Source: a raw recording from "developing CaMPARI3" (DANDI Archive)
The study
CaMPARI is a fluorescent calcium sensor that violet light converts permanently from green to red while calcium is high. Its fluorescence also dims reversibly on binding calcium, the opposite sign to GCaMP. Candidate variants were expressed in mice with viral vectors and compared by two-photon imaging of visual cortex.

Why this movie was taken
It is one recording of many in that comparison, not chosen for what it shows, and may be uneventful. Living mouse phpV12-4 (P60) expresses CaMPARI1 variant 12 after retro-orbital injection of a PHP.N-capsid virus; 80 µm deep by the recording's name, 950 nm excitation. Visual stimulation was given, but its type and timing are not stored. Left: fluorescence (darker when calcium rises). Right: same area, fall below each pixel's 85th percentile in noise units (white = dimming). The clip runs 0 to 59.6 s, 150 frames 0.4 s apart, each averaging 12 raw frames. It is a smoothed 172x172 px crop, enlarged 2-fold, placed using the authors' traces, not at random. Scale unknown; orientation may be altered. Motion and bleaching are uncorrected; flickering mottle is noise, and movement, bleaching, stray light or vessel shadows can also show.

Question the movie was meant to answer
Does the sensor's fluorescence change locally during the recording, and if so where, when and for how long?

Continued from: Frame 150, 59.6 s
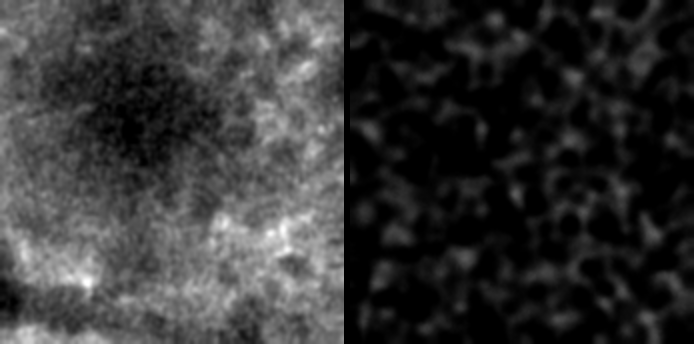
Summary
The superficial visual cortex here is probably layer 1 neuropil, where dendrites, axons and synapses labelled with CaMPARI1 variant 12 form a nearly continuous mesh around unlabelled profiles and probable vessels or their shadows. Calcium entering active processes should dim the sensor, and pumps and exchangers should let it recover. No violet conversion is needed for this signal.

The main change is shared by the whole neuropil. Its recorded fluorescence drifts down by about 3% over the minute, with reversible dips on top. The clearest run from 34.0 to 36.4 s (a loss of a little over 2%, mostly regained by 42 s) and from 50.8 to 52.4 s (about 1.4%, to the lowest level of the clip); smaller dips fall near 10, 18, 21.5, 25 to 26, 30.2 and 46.4 s. Strands and dark profiles show almost no sideways shift and no consistent loss of sharpness, so tissue movement is not a supported explanation, although a small depth change could escape notice. Bleaching may add to the drift but cannot explain the recoveries.

One local site stands out: a V-shaped patch that dims at about 30.0 s, is deepest at 30.8 s and recovers by 32.0 s.

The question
Yes, fluorescence changes, both across the field and locally, but calcium is not established as the cause. The V-shaped patch, between the broad dark area and nearby bright processes, loses about 11% beyond the shared change for about 2 s. It is larger than the noise readily gives, no brightening matches it, and it did not clearly repeat. Other sites, such as the spot beside the dark area (about 46.0 to 48.0 s) and the spot beside a thin bright process (56.4 to 58.0 s), last about as long as a smoothed noise peak or little more, and brief brightenings are as strong. Without stimulus times, none can be called a visual response, and sparse activity could be missed.

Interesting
1. The whole neuropil dims and recovers together over seconds. Synchronous axonal and synaptic calcium is one explanation: neuropil activity in mouse visual cortex is coherent over at least 200 µm [PMC5519560]. Absorption by blood is another, since calcium-insensitive GFP there also dims during gratings [PMC12119086]; excitation changes and slight defocus remain possible. Another recording of this dataset, from a different animal and variant, cycles regularly about every 8 s, as a repeated stimulus might cause; no such period is clear here. I am confident of the shared change, not of its cause. A calcium-insensitive label, vessel imaging and stimulus, pupil and running records would separate these.

2. The V-shaped patch near 30.8 s could be a short branch or synaptic cluster taking up calcium. I am moderately confident that it is a real local dimming, less so that it is calcium. Sparse labelling, a second-colour sensor that brightens with calcium, and repeated, timed stimuli would test it.

3. The dimming takes seconds to reverse. If calcium causes it, the sensor may set part of that pace, because the original CaMPARI1 unbinds calcium slowly [PMC6202339]. My confidence is low for this variant; imaging it beside a fast sensor would show how much of the delay belongs to the tissue.

